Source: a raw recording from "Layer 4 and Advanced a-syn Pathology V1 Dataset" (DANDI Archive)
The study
Alpha-synuclein preformed fibrils, which seed Lewy-like aggregates, were injected into mouse primary visual cortex (V1). Neuronal calcium was imaged in vivo to follow layer 4 activity (3-6 months after injection) and, in another mouse line, an advanced stage.

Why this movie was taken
One of many runs in the collection, which includes visual stimulation and spontaneous activity. Live Scnn1a-Cre:GCaMP8s mouse 1095, 3 months after injection; fibrils or control is not stated. DG is read as drifting gratings; stimulus times are not stored. Two-photon GCaMP8s, mainly in layer 4 excitatory neurons, brightens when they fire and does not label aggregates. Left: fluorescence, fixed contrast. Right: same field, dF/F against each pixel's 30th percentile in this clip, black 0% to white +31%; fine speckle is noise, embossed edges are motion. Excerpt of 600 of 1500 raw frames (10 Hz), 4 averaged per frame: 150 frames, 0.4 s apart, 0-59.6 s. Rigidly aligned and smoothed; bleaching not corrected. Depth and scale are not recorded; orientation may be rotated or mirrored. Brief events may be blunted, and steadily active cells may look dark at right.

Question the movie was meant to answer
Which labelled cells, if any, change fluorescence during the run, when, and are changes shared or independent?

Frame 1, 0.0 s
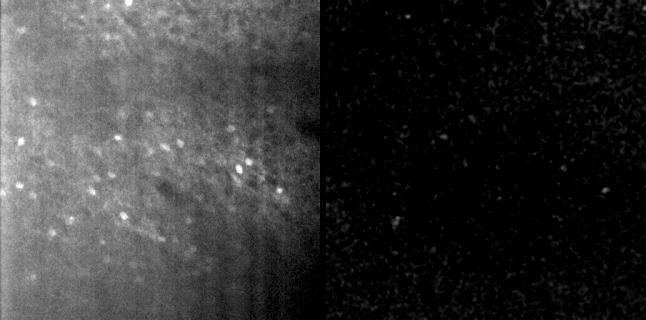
Layer 4 excitatory neurons of V1 are the main input stage here: they receive visual drive from the thalamus, excite one another locally and pass activity on, largely to layer 2/3. When such a neuron fires, calcium enters through voltage-gated channels and GCaMP8s brightens, then dims as calcium is pumped out and buffered. The run, probably with drifting gratings, tests which cells respond and whether they do so together. In other work alpha-synuclein fibrils recruit the neuron's own protein into aggregates that can disturb synapses and excitability, but this mouse's treatment is not given and aggregates are unlabelled, so the clip alone cannot assign an effect to pathology.

At the start the population is mostly quiet relative to its own baseline. Scattered compact cell bodies stand out from a diffuse haze, probably dendrites, axons and out-of-focus cells; their brightness could mean high indicator expression, sustained calcium or filled, unhealthy cells, and one frame cannot separate these. In dF/F only a few of these same bodies are faintly raised, with no field-wide rise. That could be weak or decaying calcium in single cells, or slight motion of bright somata. The dark gaps in the haze are probably blood vessels.

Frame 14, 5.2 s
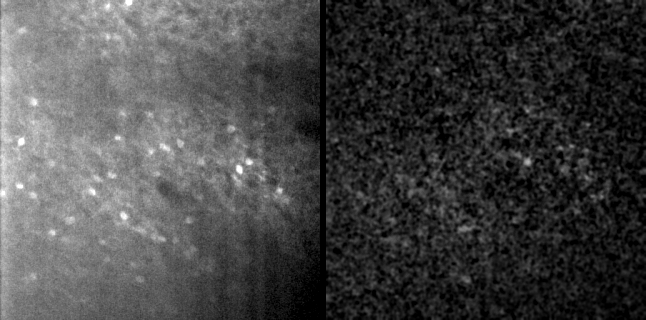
Individual layer 4 neurons are firing briefly and at different times, so calcium rises cell by cell. A small, bright soma already faintly raised at 0.0 s peaks at 0.8-1.2 s, is weaker at 1.6 s and is back near baseline by 2.0-2.4 s, so its first faint signal was probably the start of a real event. A different neuron, dim at rest between the middle of the field and the brightest pair, then brightens by almost half at 3.6 s and is still fading at 5.2 s. Such a rise and slower fall fits a short burst of spikes followed by calcium clearance and indicator unbinding. A third soma joins at 4.0 s, and one on the far side of the pair at 4.4 s, a partial overlap.

By 5.2 s a weak rise spreads across the field, but it is not the first: tissue signal also rises near 1.2, 2.0 and 4.0 s and falls in between, swinging by about 7%. The fine texture brightens with it and keeps its pattern, so shared neuropil input, or a change in collected light, is likelier than axial motion. Without stimulus times, grating responses and spontaneous firing cannot be separated.

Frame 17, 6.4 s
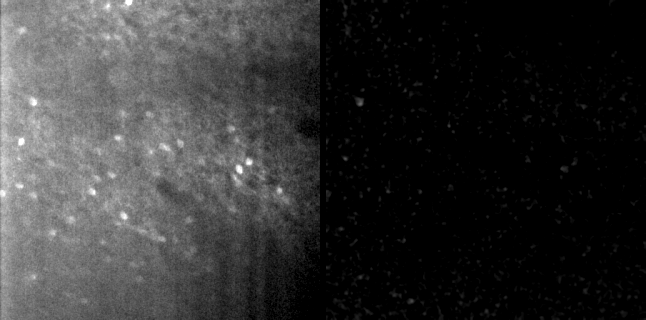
The shared rise at 5.2 s does not last. Signal across the whole field falls stepwise by about 7%, and by 6.4 s most tissue sits below its own baseline. A drop this broad is not many neurons independently ending bursts; falling neuropil activity as common input ends is a better candidate. Fine processes and texture dim in step with the haze instead of blurring or sharpening, so there is no sign that the focal plane moved. A dip in excitation or collected light could still contribute.

Against this fall, the neuron that flared near 3.6 s is only weakly raised at 6.0 s and indistinct at 6.4 s, as its calcium clears. A bright soma near one edge of the field rises by 5.6 s and stays about 10% above its surroundings through 6.4 s while the tissue holds still, so it probably fired on its own. A neighbouring soma is raised only until about 6.0 s, and a spot just beside the brightest pair is brief. Few cells remain active, with no lasting shared response.

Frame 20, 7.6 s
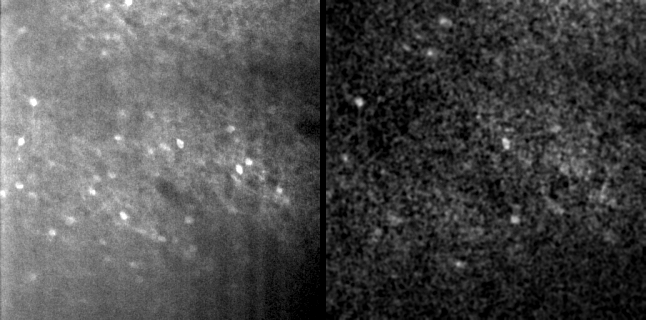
Several scattered layer 4 neurons now fire together, within a rise of the whole tissue, which points to a shared input. Signal starts recovering toward one side of the field at 6.8-7.2 s, then rises across nearly all of it by 7.6 s. The fine texture brightens along with the haze and keeps its pattern, so a rise in neuropil activity, with a possible change in collected light, explains it better than a focus change.

The strongest case for firing is a soma near the middle of the field, quiet at 7.2 s and about 20% above its surroundings by 7.6 s. That abrupt onset fits calcium entry during a burst. At least four other somata, well apart, rise by 12-16% relative to their own surroundings in the same step, more than the tissue-wide change can account for. Common drive, possibly visual, would produce this; chance overlap cannot be excluded from one event. Earlier, the brighter soma of the bright pair and a dimmer neighbour rise briefly at 6.8 s.

The soma near the edge falls after 6.4 s and takes part again at 7.6 s, so it can be active both alone and with the others.

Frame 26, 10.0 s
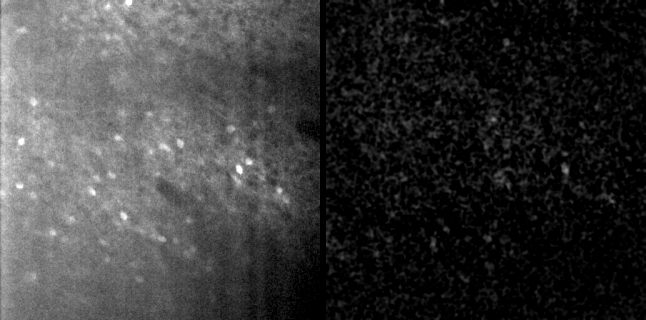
The neurons that rose together at 7.6 s now switch off one by one, so their shared onset is followed by separate endings. The middle soma strengthens slightly at 8.0 s and then falls to a quarter of that by 8.4 s, even though the tissue around it brightens over the same step. Calcium clearance can be that quick: GCaMP8s falls by half in about 0.2 s in fly visual neurons (PMC10060165). A dim soma below it also peaks at 8.0 s and halves by 8.4 s, the edge soma declines gradually until about 9.6 s, and the neuron that flared at 3.6 s stays raised to 9.2 s. Cells leaving focus would fade together, so these staggered falls support real bursts.

A cluster of cells and processes beyond the bright pair behaves differently: it is raised from about 8.0 to 9.2 s and is lost by 10.0 s, probably persistent local activity. At 9.2 s, diffuse signal is strongest across the middle of the field, perhaps shared neuropil input. By 10.0 s nearly all tissue is at or below baseline, too uniform a drop to attribute to somatic spiking alone; the brighter soma of the pair is faintly raised.

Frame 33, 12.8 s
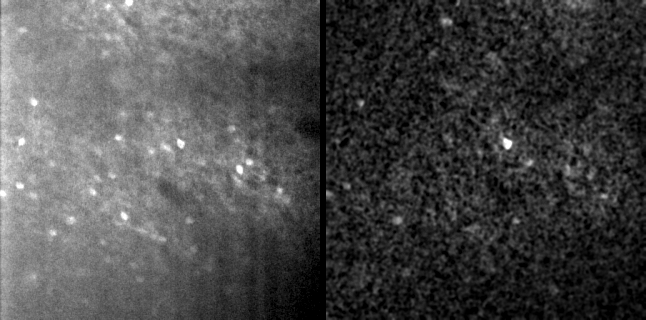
A neuron near the middle of the field now fires strongly, the clearest single-cell event since 3.6 s. It is indistinct at 12.4 s, then at 12.8 s stands nearly 30% above the tissue around it and clearly brightens in fluorescence. The surrounding signal changes little over that step, so calcium entry during a burst explains it. It lies at the position of the soma that rose at 7.6 s, so the same neuron is probably firing again.

Before this, signal across the tissue sinks further, lowest at 10.8 s, and jumps back between 11.2 and 11.6 s. Fine texture and haze fall and recover together without blurring, so falling and returning neuropil input, or light collection, is likelier than depth motion. Several scattered somata emerge with the recovery: the strongest, on the far side of the field, rises more than 20% above its surroundings at 11.6 s, and others by 10-15%. They end at different times, one by 12.4 s and the rest by about 13 s. A shared onset with separate endings again suggests common drive that each neuron follows in its own way.

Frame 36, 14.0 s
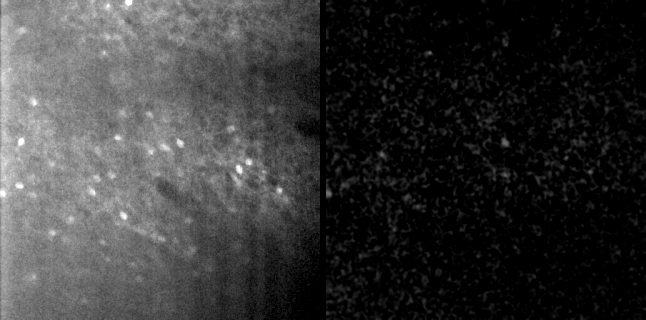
The middle neuron's calcium event runs its course: it peaks at 13.2 s at about 35% above its surroundings, drops by 13.6 s and is only faint at 14.0 s. This rapid rise and fall within about a second fits a short burst, with calcium then pumped out and buffered as GCaMP8s releases it. The decline is measured against the tissue next to it, so the wider drop does not explain it.

Other neurons join only briefly. A soma beyond the bright pair flares at 13.2 s, has lost more than half of its signal by 13.6 s and is quiet by 14.0 s, while two dimmer spots beside the middle neuron rise only at 13.2 s. These could be weak bursts with partly shared timing.

Weak diffuse signal lingers around the bright pair at 13.6 s, then nearly all tissue falls to or below baseline by 14.0 s. Fine texture dims in proportion and does not sharpen, so waning neuropil input or a change in collected light is likelier than depth motion.

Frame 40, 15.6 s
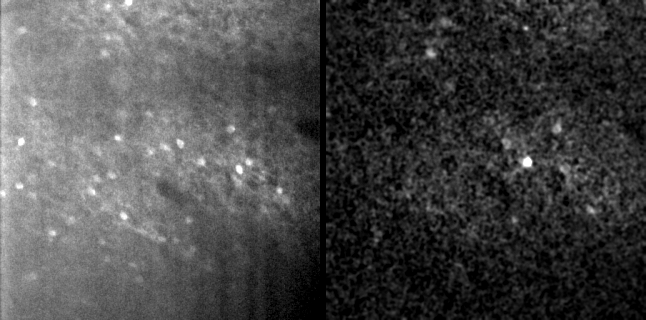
A second neuron now fires strongly, and it starts while the tissue around it is quiet. Lying between the middle neuron and the bright pair, it is barely evident at 14.4 s, rises at 14.8 s as most of the field falls below baseline, and is 45-48% above its surroundings at 15.2 and 15.6 s. The soma also emerges clearly in fluorescence. A local rise against a falling background is best explained by calcium entry during a burst, and its persistence suggests repeated spikes, or one large burst not yet cleared. It sits at the same position as the dim cell that flared at 3.6 s and reaches a similar peak, so this is almost certainly a second event in that neuron.

A distant soma is also raised from 14.8 s onward, in step with the strong neuron. At 15.6 s the middle neuron, a soma near the bright pair and one beyond it rise 13-18% above their own surroundings as the whole field brightens, so shared input could be recruiting them. The strong neuron leads that wider rise by about 0.8 s; this order alone does not show that it drives the others.

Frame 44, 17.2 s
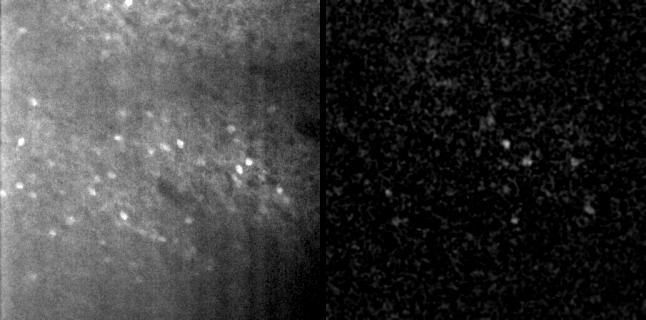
Several layer 4 neurons now fire in a staggered sequence, with each calcium transient on its own time course. The second neuron fades first: it has lost almost half of its signal by 16.0 s and more than half by 16.4 s, while the tissue around it stays raised, which points to calcium clearance rather than a shared drop. As it declines, the middle neuron flares at 16.0 s, about 3 s after its previous event, and remains strong at 16.8 s even as the field darkens.

A soma beyond the bright pair also peaks at 16.0 s, at nearly 50% above its surroundings, and fades more gradually. A further neuron, below the middle one, rises at 16.4 s and is clearest at 16.8 s. The weak rises at 15.6 s in the first two were therefore probably burst onsets. Partly shared input with different responses, or local excitation, could produce this overlap; the order does not establish a circuit.

By 17.2 s these cells are weaker and most tissue is at or below baseline. The image keeps its sharpness as it dims, so falling neuropil input, with a possible light change, is the likelier cause of that wider drop.

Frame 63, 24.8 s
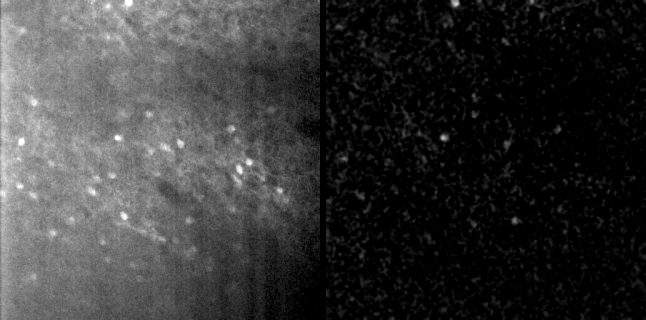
Activity passes between different sets of layer 4 neurons, and some neurons fire again. The cells active at 17.2 s are mostly quiet by 18.4 s, when the partner of the brighter soma in the bright pair becomes active: it builds from 18.4 s, peaks near 18.8 s at almost 20% above its surroundings and lasts to 19.2 s, while its close neighbour shows nothing and nearly all tissue is below baseline.

At 19.6 s a resting-bright neuron on the other side of the middle one is raised, with several others, as the tissue shifts sideways, so only the strongest cells suggest firing. The middle neuron then bursts at 20.0 s, over 30% above its surroundings, and by 20.8 s its tail and the resting-bright neuron stand alone in dark tissue. A soma close to that neuron fires at 21.6-22.4 s. The middle neuron is quiet at 22.4 s and strong again at 23.6-24.0 s, a separate event. The neuron below it peaks with it at 24.0 s, more strongly than near 16.8 s, but was silent at 20.0-20.8 s. Partly shared input fits this loose pairing better than fixed coupling. By 24.8 s both are weak, while the resting-bright neuron remains raised. The irregular spacing cannot be tied to gratings without stimulus times.

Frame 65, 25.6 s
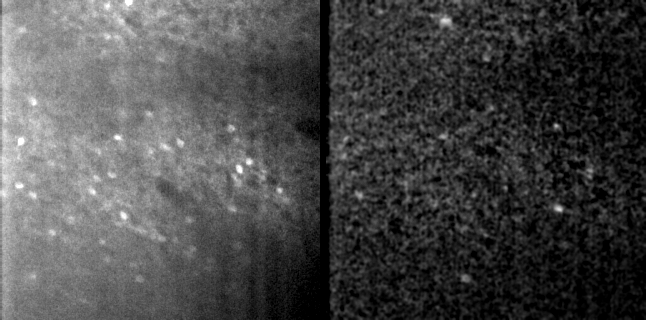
Three layer 4 neurons fire within about half a second of each other but lose their calcium at different rates. The far neuron, already raised at 24.8 s, strengthens at 25.2 s, so its burst was probably still building. By then two widely separated somata, one near the field's edge and one near the bright pair, have also risen sharply from near baseline. Such synchrony across distance fits partly shared input, though chance overlap is possible.

By 25.6 s the far and edge neurons are faint, while the neuron near the bright pair remains clearly raised. The first two fade as surrounding signal rises, so a field-wide drop cannot explain their loss. Calcium clearance may, but the tissue has also shifted sideways and some bodies blur, so focus may exaggerate the speed. An isolated dim soma emerges at 25.6 s and may be starting a burst. The wider rise could be neuropil input or motion, so it is not firm evidence of population firing.

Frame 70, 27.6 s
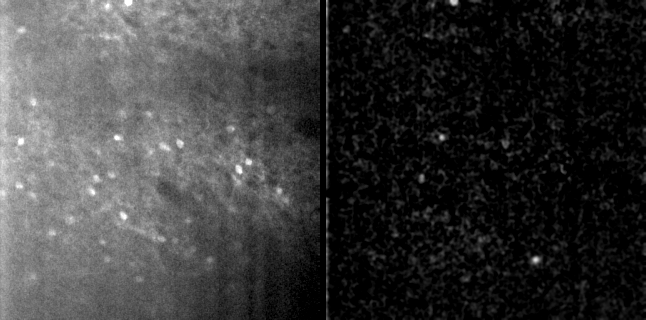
A previously quiet layer 4 neuron now fires and holds its calcium high while others finish or join at different times. This neuron, lying well apart from the bright pair, is not evident at 26.0 s, rises abruptly by 26.4 s and stays strong through 27.6 s, when a soma has also emerged there in fluorescence. It persists through two drops of the surrounding tissue, at 26.8 and 27.6 s, so repeated spikes or slow clearance of a large burst explain it better than shared input or focus.

The isolated dim soma did have a calcium event: it stays raised to 26.4 s, then fades by 27.6 s. The neuron near the bright pair has cleared by 26.4 s. A resting-bright soma peaks at 27.2 s and remains raised, with a weaker neighbour, as the field darkens, so both probably fired. Another at the field's edge is strong from 26.8 s, but motion of that bright, cut-off body could contribute.

The field's rapid fall, partial recovery and fall look more like movement than population firing.

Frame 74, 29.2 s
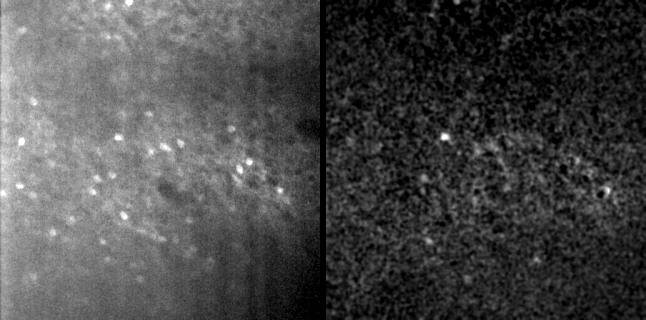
The weaker neighbour of the resting-bright soma now has the clearest burst. Its signal builds from 27.6 s to a strong peak at 28.4 s, when its soma also brightens in fluorescence, then weakens by 28.8 s and is faint at 29.2 s. It peaks while most tissue is below baseline and fades as the field recovers, so calcium entry and clearance in that cell explain it better than shared input or focus.

The previously quiet neuron dims steadily from 27.6 s and is only faintly raised by 28.8 s. This slower decay fits clearance of a large calcium load after firing has slowed or stopped.

The resting-bright soma nearly loses its signal at 28.0 s, returns at 28.4 s and is strongest at 29.2 s. It may be firing again, but by then the field has risen and bright bodies, including the bright pair, show dark centres or crescents from displacement, so motion could contribute. The broad rise at 29.2 s is likewise weak evidence for population firing.

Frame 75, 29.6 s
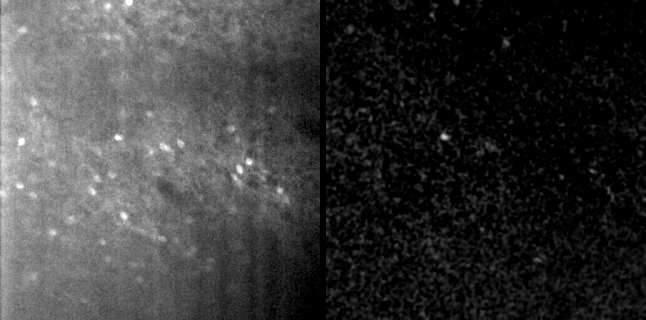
The resting-bright soma probably did fire, because its calcium signal outlasts the shared rise. Its dF/F is weaker than at 29.2 s but still stands clearly above its surroundings at 29.6 s, while most of the tissue has dropped to or below baseline. That favours a real transient now beginning to clear, although the wider drop may exaggerate its decline.

The rest of the 29.2 s rise collapses within 0.4 s. The dark centres and crescent around bright somata, including the bright pair, vanish with it, but the tissue has not moved back: it stays displaced sideways by almost the same amount. They vanish because the signal around them has fallen below baseline. Fine texture weakens along with the haze instead of sharpening, so falling neuropil input, or less collected light, explains the collapse better than a return in position or depth. The loss is uneven, deepest on the side of the field with the bright pair, and no new neuron shows a convincing burst.

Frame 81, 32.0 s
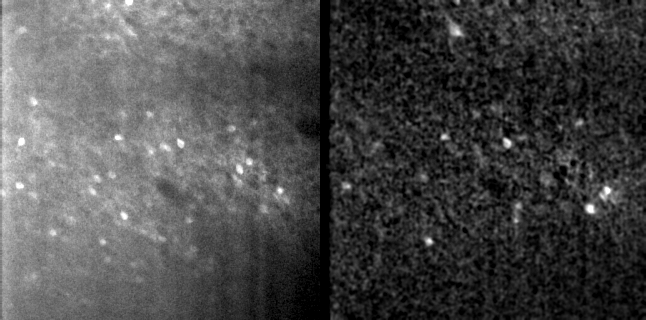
Layer 4 firing passes between neighbouring cells near the middle of the field and then spreads to cells far apart. A central neuron, lying just beside the middle neuron of earlier notes, bursts by 30.0 s, when its soma brightens in fluorescence too. It weakens at 30.4 s and is fainter by 30.8 s. It stays visible while the surrounding tissue falls to or below baseline, so calcium entry and clearance fit best.

The middle neuron itself is raised by 31.2 s, slightly weaker at 31.6 s and strongest at 32.0 s. That could mean two bursts, but the tissue shifts sideways by 31.6 s, so the dip may be motion.

Beyond the bright pair, one soma rises by 31.2 s and stays raised. Its neighbour, the cell that fired there at 16.0 s, is strong at 31.6 s, over 30% above its surroundings, and emerges in fluorescence by 32.0 s, probably sustained firing. A previously quiet soma far from all of these, among the textured tissue on another side of the field, flares abruptly at 31.2 s to about 30% and is raised again at 32.0 s; a distant small soma joins at 32.0 s. Four or more separated cells active together suggest partly shared input, though the field-wide rise from 31.2 s and dark spots around the bright pair also point to motion.

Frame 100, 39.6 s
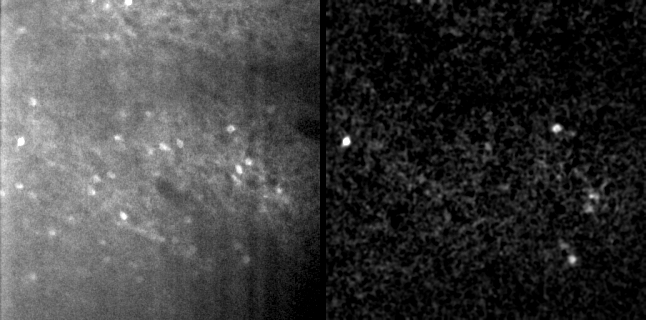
Layer 4 is at its busiest so far: up to seven of about 40 active neurons are raised at once, in changing combinations, while one resting-bright soma near the field's edge stays active for several seconds. This soma is weakly raised at 33.2 s, strong by 34.4 s, weaker at 36.0-37.2 s without returning to baseline, then strong at 38.0-39.6 s while most tissue darkens. Two bursts with incomplete clearance fit best. Its neighbour is strongest at 34.4 s and fades more gradually, suggesting partly shared input.

Beyond the bright pair, two somata peak together at 32.8 s; one declines while the other fires again near 35.6 s. A neuron past the pair's partner bursts at 34.0 s and more strongly at 36.0 s, almost 40% above its surroundings. A neuron beside the pair, raised at intervals from 34.0 s, peaks at 38.4 s and is quiet by 39.6 s, while a distant soma is raised from 37.6 to 38.8 s. At 39.2-39.6 s a neuron weakly raised at 36.0 s brightens, and one below the pair reaches nearly 50%. The late events rise against a dark field, so firing is likely. From about 33 to 38 s the image shifts and softens and the broad rises carry stripes fixed to the image, so weak events there are uncertain.

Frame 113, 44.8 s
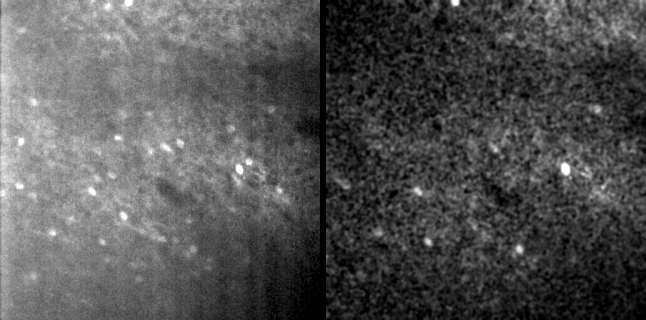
The brighter soma of the bright pair now fires strongly, its clearest event so far. It is not raised at 43.2 s, but rises at 43.6 s, is at the top of the dF/F scale at 44.0 s and is there again at 44.8 s. It starts in the same step as a rebound of the whole field, but far exceeds it, and its close partner does not rise with it, so calcium entry during a sustained burst explains this better than tissue motion, which would probably affect both.

Before this, the edge soma winds down: it weakens from 40.4 s, is almost the only cell above baseline at 42.4 s and is lost by 44.0 s, fitting slow clearance. The neuron that brightened at 39.6 s fades and returns at 41.2 s, with one of the cells below the pair and a few others, and the neuron beside the pair rises again at 42.0 s, suggesting brief, partly shared firing.

Nearly the whole field sinks by about 10% at 42.4-43.2 s and rebounds within 0.4 s at 43.6 s. The tissue holds still and fine texture dims and recovers with the haze, so depth motion is unlikely; falling and returning neuropil input or a change in light could explain it. By 44.8 s a few scattered somata have emerged, one clearly in fluorescence too, so some probably fired within that rebound.

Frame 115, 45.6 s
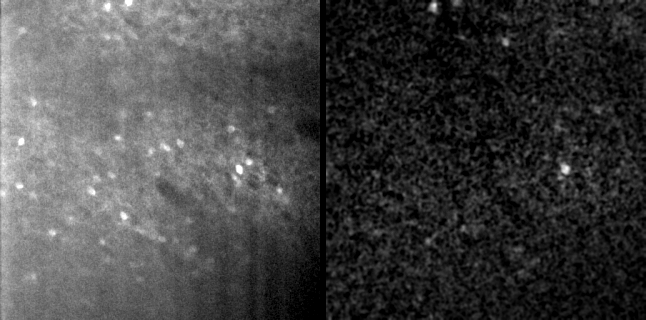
The brighter soma of the bright pair is ending its burst. Its dF/F stays at the top of the scale at 45.2 s, then falls by 45.6 s but remains clearly raised, while its partner again shows no comparable rise. More than a second of high signal followed by a decline fits sustained firing that slows or stops, with calcium then being cleared. The surrounding drop may exaggerate the fall.

At the field's edge, a resting-bright soma takes over from its cut-off neighbour: it rises at 45.2 s and stays raised as the neighbour fades. The tissue is not shifting sideways at this time, so these opposite changes suggest separate firing. A small soma farther in emerges at 45.6 s against a darker field, possibly starting a burst, and the neuron beside the pair is weakly raised again.

Of the somata scattered at 44.8 s, one has lost most of its signal by 45.2 s and another fades more gradually. The whole field sinks with them but does not sharpen, so calcium clearance and falling neuropil input, or a change in light, probably act together.

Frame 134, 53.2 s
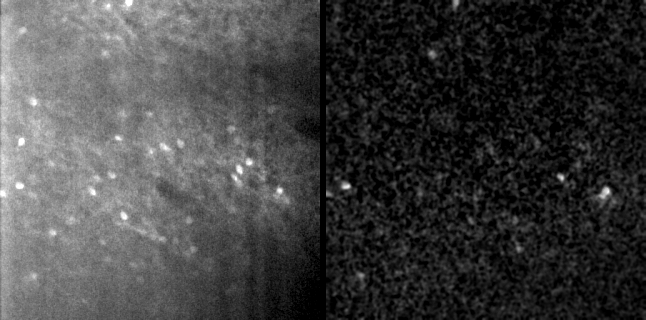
Layer 4 firing shifts again between small sets of neurons, and the two somata of the bright pair are again active at different times. The brighter one has nearly cleared by 46.8 s. Its partner is raised at 50.8 s, about 16% above its surroundings when nearly all tissue is below baseline, so a real calcium event fits better than shared input. By 52.0 s it is close to the surrounding level.

The resting-bright edge soma that was active before 43 s is raised again at 49.2-50.4 s and fading at 50.8 s. A neuron beside a long process starts to rise at 50.8-51.2 s, while the field is still dark, and reaches about 40% at 52.4 s, emerging in fluorescence; by 53.2 s it is nearly quiet. Cells beyond the pair, one of them also raised at 47.6-49.2 s, rise at 52.0 s, and one stays strong as the field darkens, suggesting sustained firing. A small neuron beside the pair and another near the field's edge are clear by 53.2 s.

The cut-off edge soma is strong again at 46.8 s as its neighbour weakens, in an image that hardly shifts, so alternating firing remains the better reading. The field-wide rises at 48.0 and 52.0 s and deep fall at 50.8 s come without blur, favouring neuropil input or light collection over depth motion.

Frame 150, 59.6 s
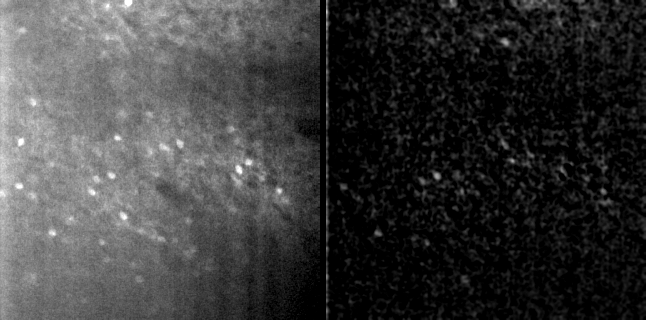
Layer 4 firing stays sparse to the end of the clip, moving through single neurons rather than the whole population. The cells beyond the bright pair have lost their signal by 54.4 s, while the small neuron beside the pair remains weakly raised as almost everything else falls below baseline. A neuron near the middle of the field begins to rise at 55.6-56.0 s in dark tissue, when the bright pair's partner is also weakly raised, fires strongly at 56.4 s as its soma brightens in fluorescence, and is back near baseline by 57.6 s. The resting-bright soma near the edge, quiet at 54.4 s, is raised again from 56.8 to 57.6 s, so it probably re-fired.

At 58.4 s another neuron is strongly raised, about 30% above its surroundings; by 59.6 s it has faded and its close neighbour, also raised at 53.6-54.4 s, is the clearer of the two. Close neighbours can therefore be active at different times. The broad fall at 54.4 s and rise by 56.4 s again come without clear blur, so neuropil input or light changes are likelier than motion. Overall, transients are sparse and local, but they bunch in time more than independent firing would; their link to gratings or pathology remains unknown.

